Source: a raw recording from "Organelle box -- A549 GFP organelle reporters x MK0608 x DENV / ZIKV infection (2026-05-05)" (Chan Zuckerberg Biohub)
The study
Live human lung adenocarcinoma cells (A549), each well carrying one GFP organelle marker and one mCherry virus reporter, are filmed with or without dengue or Zika virus, in MK-0608 (an inhibitor of viral genome replication) or DMSO.

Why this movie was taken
It is one of many fields in a systematic collection on organelles, infection and drug. This well is uninfected with 30 uM MK-0608, a drug-only control; companion wells are uninfected with DMSO and Zika-infected with DMSO. Top left: GFP-TOMM20 (mitochondrial outer membrane), maximum projection that may not span the whole cell depth. Top right: label-free phase, one plane. Bottom left: mCherry pAL17, a Zika translocation sensor; from general knowledge, such sensors are anchored in the endoplasmic reticulum and enter the nucleus when cut by viral protease. Bottom right: merge, GFP green, mCherry magenta. Spinning-disk confocal; 0.353 µm per pixel; 4 frames at 0, 6, 12 and 18 h after the first frame. The time of drug addition is not given. Fluorescence is reduced in size, gamma 0.7, fixed contrast, and may saturate; bleaching, drift and focus are uncorrected. Cells can move, divide or detach unseen between frames.

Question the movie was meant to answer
In uninfected cells given MK-0608, do the mitochondria, cell number and shape, or sensor location change over 18 h, and if so how?

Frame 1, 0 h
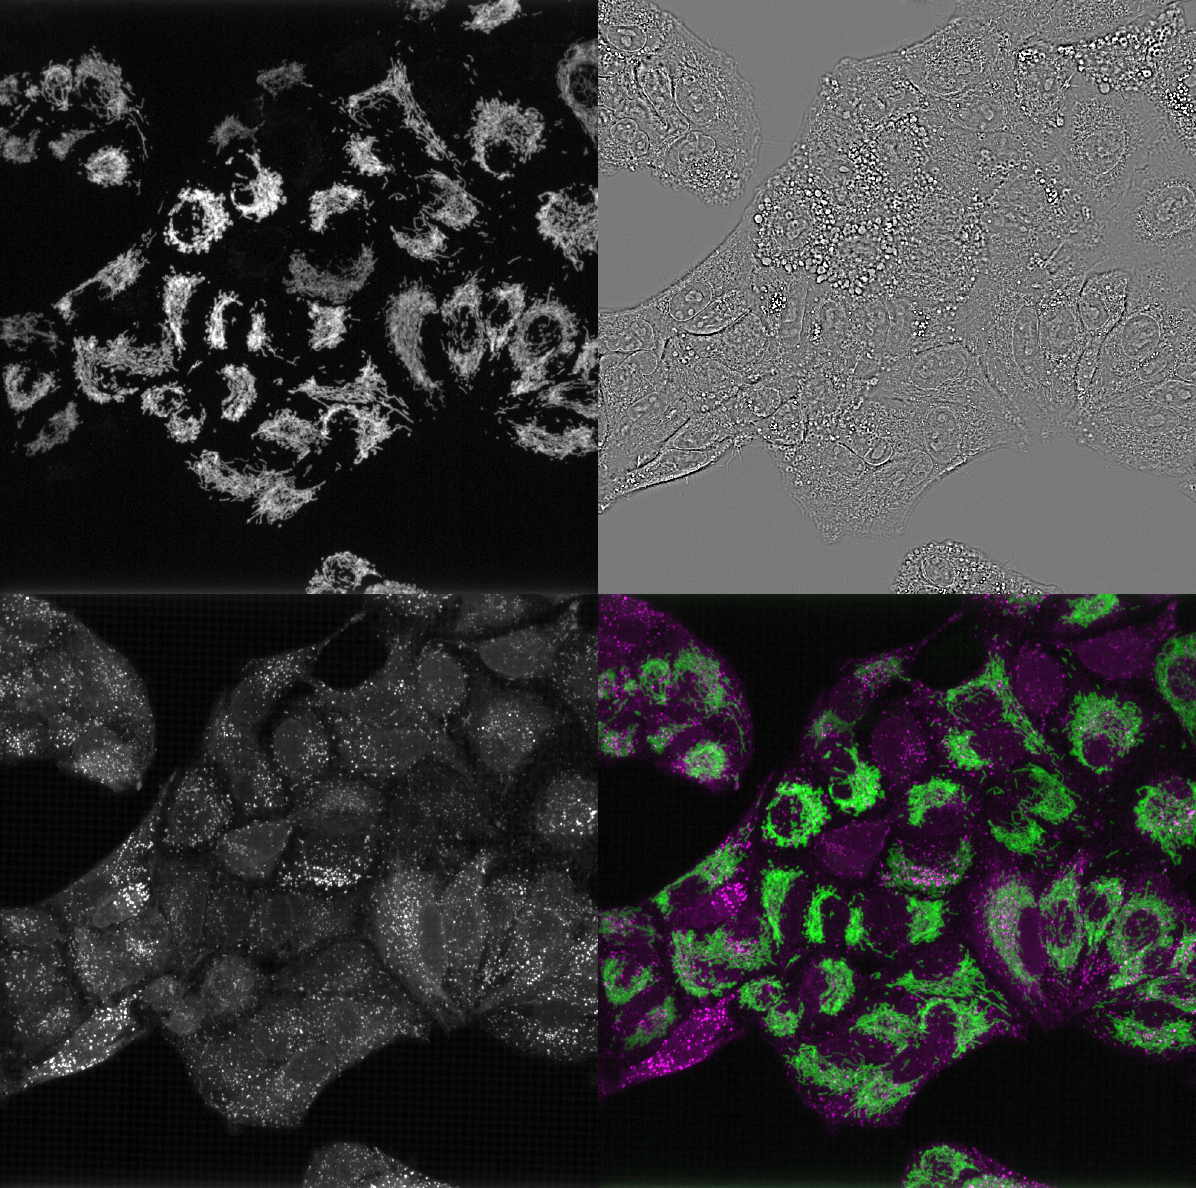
These are A549 lung epithelial cells growing as spread islands joined edge to edge, with bare substrate over roughly a fifth of the field. Their mitochondria normally form tubules that move along microtubules and continually fuse and divide; TOMM20, an outer-membrane import receptor, shows their shape but not their respiration. MK-0608 is a nucleoside analogue that blocks the flaviviral RNA polymerase. With no virus here, any effect would have to be on the host. Mitochondrial RNA polymerase is a plausible off-target: it incorporates related 2'-C-methyl nucleotides, though inefficiently, and then stalls (PMC3499576).

Most cells look healthy and attached, with filamentous TOMM20 networks forming caps or rings around the nuclei. Expression varies, and a few cells have almost no TOMM20 signal. In the upper left of the main island, two cells hold shorter, rounder, brighter mitochondria among neighbours packed with refractile vesicles or droplets; a second loaded patch lies at the upper right. Some of the most loaded cells barely express TOMM20, so vesicle load and mitochondrial shape need not be linked. Strong TOMM20 expression could itself thicken mitochondria, and similar bright, vesicle-rich cells occur in an uninfected DMSO field, so this is not a drug signature.

The sensor lies diffusely through the cells and in puncta, probably lysosomes or aggregates. Many cells already show a faint, smooth, nucleus-sized disc beside the TOMM20 cap, but no nucleus is strongly filled, as expected without viral protease. Since the time of dosing is unknown, this is a starting point, not necessarily an undrugged baseline.

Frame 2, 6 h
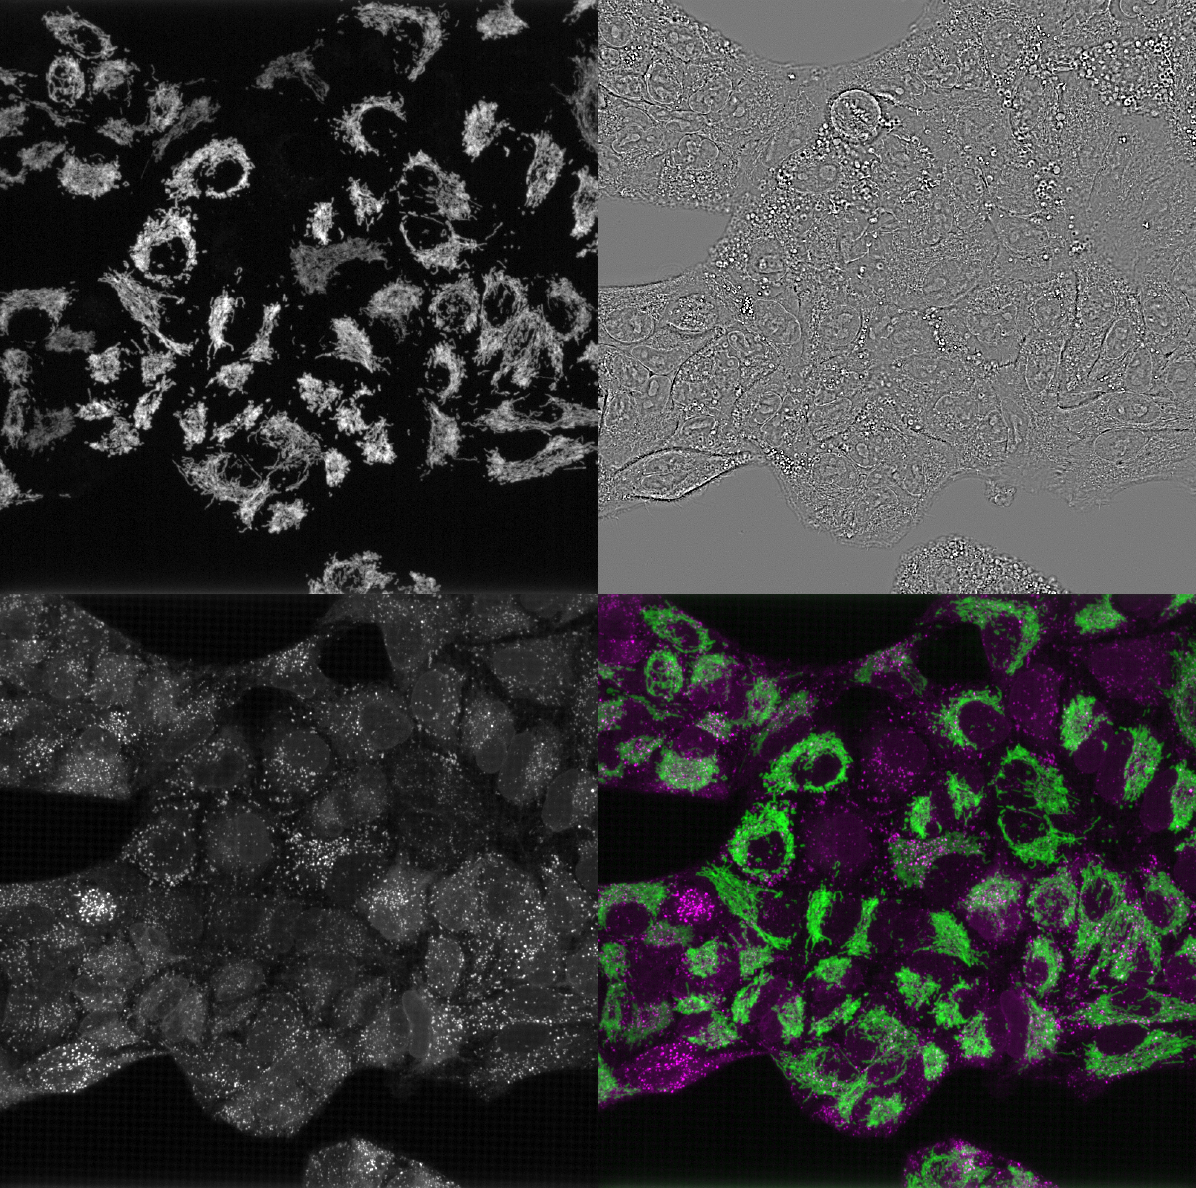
The cells keep spreading and dividing, so 30 µM MK-0608 has not visibly stopped growth. The upper-left island has joined the main one across part of the bare gap, the lower edge has advanced, and cells now cover about 86% of the field against about 79% at 0 h. More, smaller TOMM20 clusters now pack the lower centre, several side by side as if in daughter cells, though migration or regrouping could contribute. One rounded cell in phase near the island's upper edge is probably in mitosis: its outline is smooth and unblebbed, and a dense, textured bar crosses its centre, as a metaphase plate would. It has little signal in either marker, so neither chromosomes nor mitochondria can confirm this.

Mitochondria stay largely tubular, with networks rearranged as cells move. The upper-left ring-shaped networks still contain short elements, while the refractile vesicles there are fewer and more dispersed, which argues against progressive stress across the island.

The sensor remains punctate and diffuse. Its smooth nucleus-sized discs are no more prominent than at 0 h, about 1.6 times the signal around them at both times. Without virus, this is probably basal leakage or signal from thicker cell centres, not viral cleavage.

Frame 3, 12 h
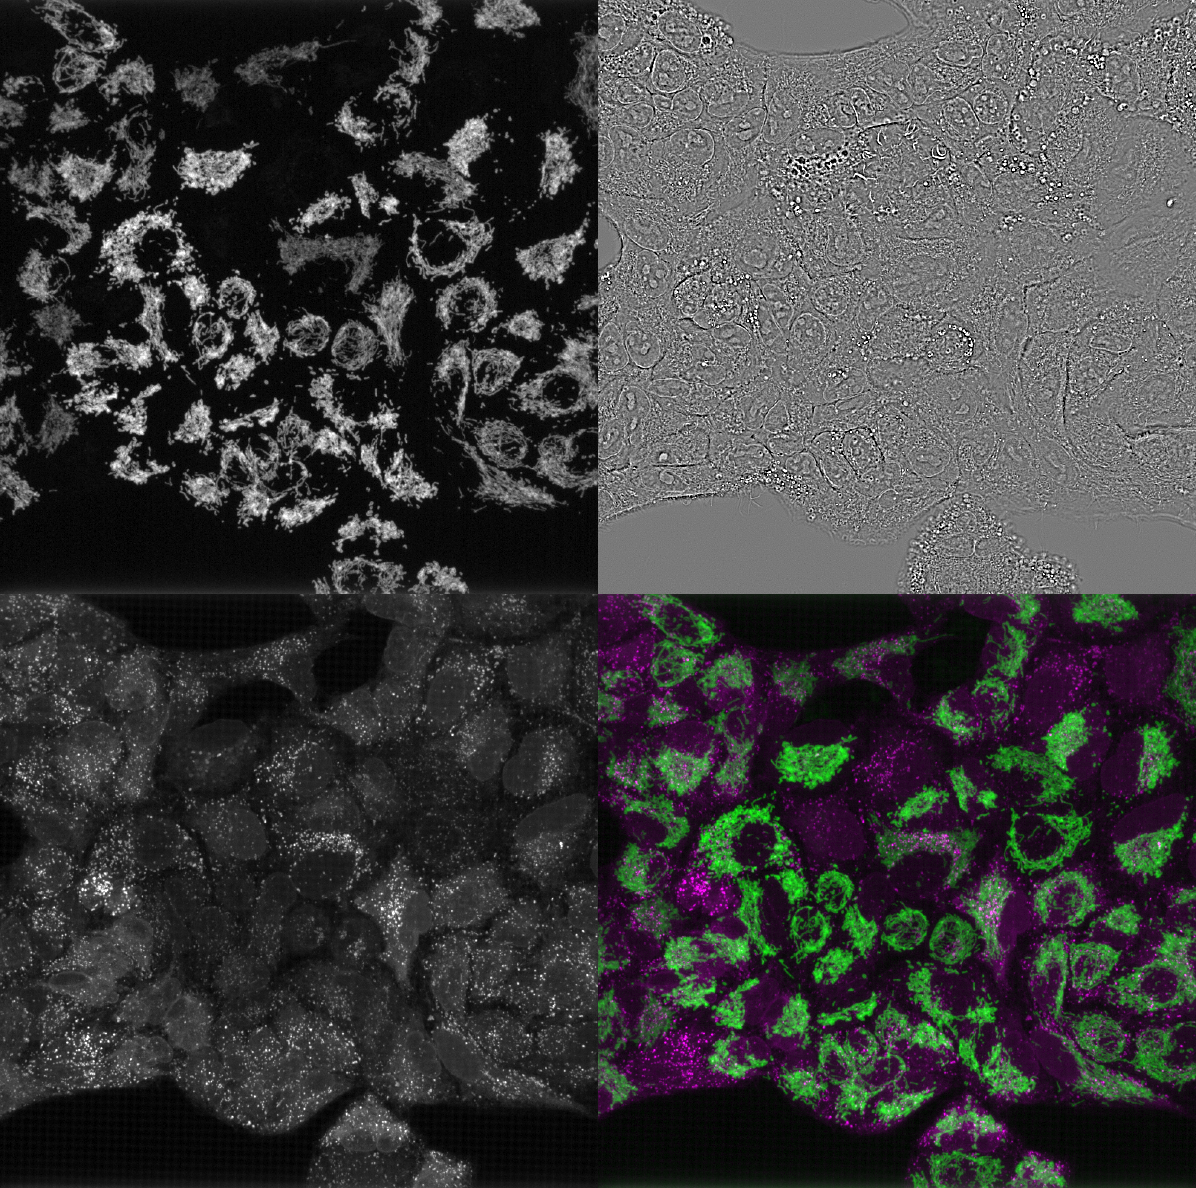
The sheet keeps closing over bare substrate: the left-hand gap has shrunk to a remnant, and the small lower island has extended up to touch the main edge. Cells are still motile and probably dividing under MK-0608. Small, round TOMM20 cages now sit in neighbouring pairs in the middle of the island, some with similar brightness and texture, as expected of sister cells respreading after mitosis; one pair also shows in the sensor as two small cells with dark, sensor-poor rims. No division was caught.

The rounded cell seen at 6 h is gone. Two small, close nuclei now lie near its site, within a patch that was almost without sensor then and remains so, which makes a completed division the likeliest outcome. The dark vesicle cluster nearby is probably not its remains: it coincides with the mitochondrial network of a separate, TOMM20-bright neighbour that is still flat and attached.

Mitochondria remain tubular, with filaments wrapping even the smallest cells. Short elements persist in the large upper-left ring cell without spreading across the sheet, so any block of mitochondrial transcription is not visibly fragmenting the network, although TOMM20 cannot report its function. The sensor is still diffuse and punctate, with faint nucleus-sized discs of unchanged contrast and no strong nuclear filling.

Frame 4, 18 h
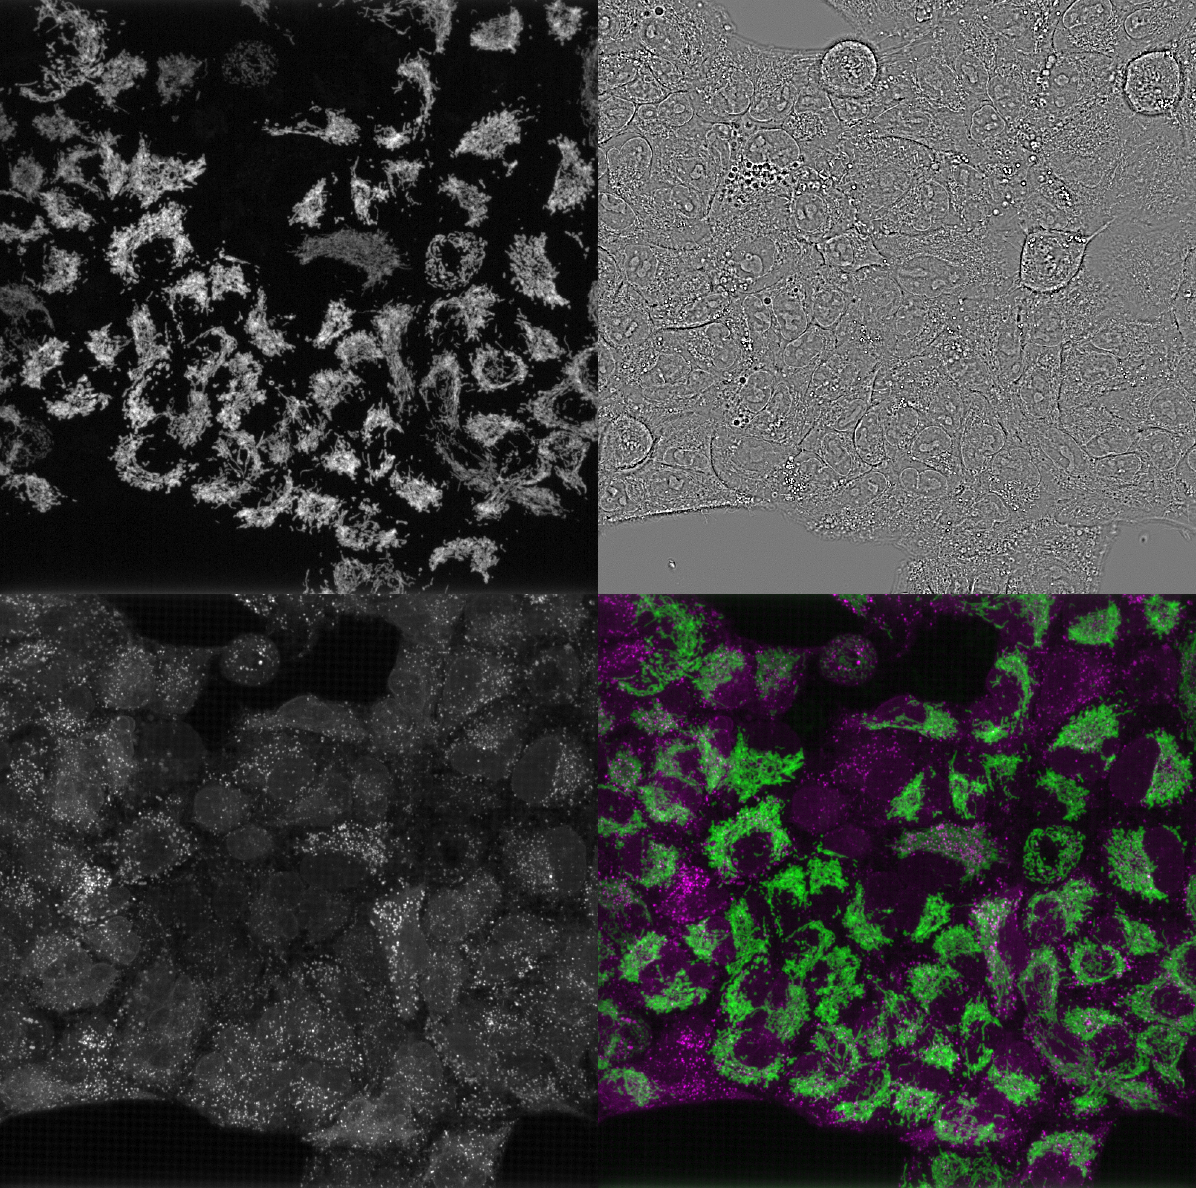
The cells are still cycling after 18 h in view, and the clearest sign is rounding: four rounded cells now stand out in phase, against none at 12 h. One, on the right, lay flat at 12 h with long TOMM20 filaments ringing its nucleus. It has drawn into a compact, angular body, still tethered by a thin process, with shorter, separate mitochondria around a centre that is also clear of sensor. Another, at the upper edge, expresses TOMM20 weakly but shows the same scattered short elements, where a dim, flat network lay at 12 h. This fits mitotic entry, when CDK1–cyclin B is known to promote Drp1-driven fission (PMC7998912). Smooth outlines without blebs favour mitosis over death, but chromosomes are unlabelled. Another field of this drug well shows no such cluster at 18 h, which favours coincidence over a drug-delayed mitosis, though six-hour gaps cannot settle it.

Elsewhere the left gap has closed and the lower island has merged broadly, so cells cover about 94% of the field. The round paired cages have opened into one-sided caps, as expected of cells respreading after division. Interphase mitochondria remain mostly tubular. Dark vesicles persist locally, and the sensor shows no strong nuclear filling. MK-0608 therefore causes no obvious sheet-wide toxicity; uninfected DMSO fields spread, gain TOMM20 clusters and show a small drop in filament length to a similar degree, though too few fields were compared to exclude subtler effects.

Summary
These A549 cells form a migrating, proliferating epithelial sheet whose mitochondria are reshaped as cells spread and probably divide. At 0 h, separate islands held mostly filamentous TOMM20 networks, with shorter, rounder mitochondria in two bright cells beside a patch rich in refractile vesicles. By 6 h the islands had begun joining, smaller TOMM20 clusters packed the lower centre, and the vesicles were sparser. One rounded cell at 6 h, with a plate-like bar at its centre, was replaced by two close nuclei in the same sensor-poor patch at 12 h, which strongly suggests a division. Also at 12 h, neighbouring small cells carried round mitochondrial cages, and the left gap was nearly closed. By 18 h that gap had closed, the lower island had merged broadly, and four cells were rounded. Two of these, flat with tubular networks at 12 h, now held short, scattered mitochondria, as expected in mitosis. The sensor stayed diffuse and punctate, with faint nucleus-sized discs throughout.

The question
Largely answered for visible changes. The cells' cover rises from about 79% to 94% of the field, and TOMM20 clusters rise about 1.5-fold by automated count; this approximates cell number, and migration contributes. Cells join and pack more tightly, and several round up at 18 h. Mitochondria rearrange from rings and arcs into cages and compact caps, but most remain tubular in all four frames. Average filament length falls only about 10%, partly through crowding. The sensor does not redistribute: its nuclear discs stay about 1.5–1.65 times the surrounding signal in all frames, whereas the same measure in a Zika-infected DMSO field climbs from 1.6 to 3.0. Uninfected DMSO fields show comparable growth, filament shortening and discs, so none of these changes looks drug-specific. One well per condition, an unknown dosing time and a marker blind to respiration leave subtle or functional effects open.

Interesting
1. Four rounded cells coincide at 18 h. The nucleoside analogue could be slowing mitosis, or several cells could have entered it by chance; some could be dying. Mitosis is likely for at least two. Another field of the drug well shows no such cluster, and the other uninfected fields compared have at most two rounded cells per frame, so chance is favoured and drug delay is speculative. DNA-labelled imaging every 5–10 minutes, with DMSO and a death dye, would measure mitotic duration and fate.

2. The refractile vesicle patch thins after 0 h, while a dark vesicle cluster lies over a TOMM20-bright, attached cell at 12 and 18 h. Vesicle patches also thin in uninfected DMSO fields, so this is probably culture physiology, not the drug. Cells may be consuming lipid stores, clearing vacuoles or simply dispersing; focus could also change vesicle contrast. BODIPY and LysoTracker with cell tracking and z-stacks would separate these.

3. Uninfected cells show smooth sensor discs beside TOMM20 caps, brighter than their surrounding cytoplasm, from 0 h onward and equally in DMSO. Basal nuclear leakage or cleavage by host proteases could raise the false-positive threshold, but cell thickness could contribute. Moderately sure they are nuclei; cause uncertain, but neither drug nor time drives it here. A nuclear dye, a cleavage-resistant sensor and immunoblotting would test this.

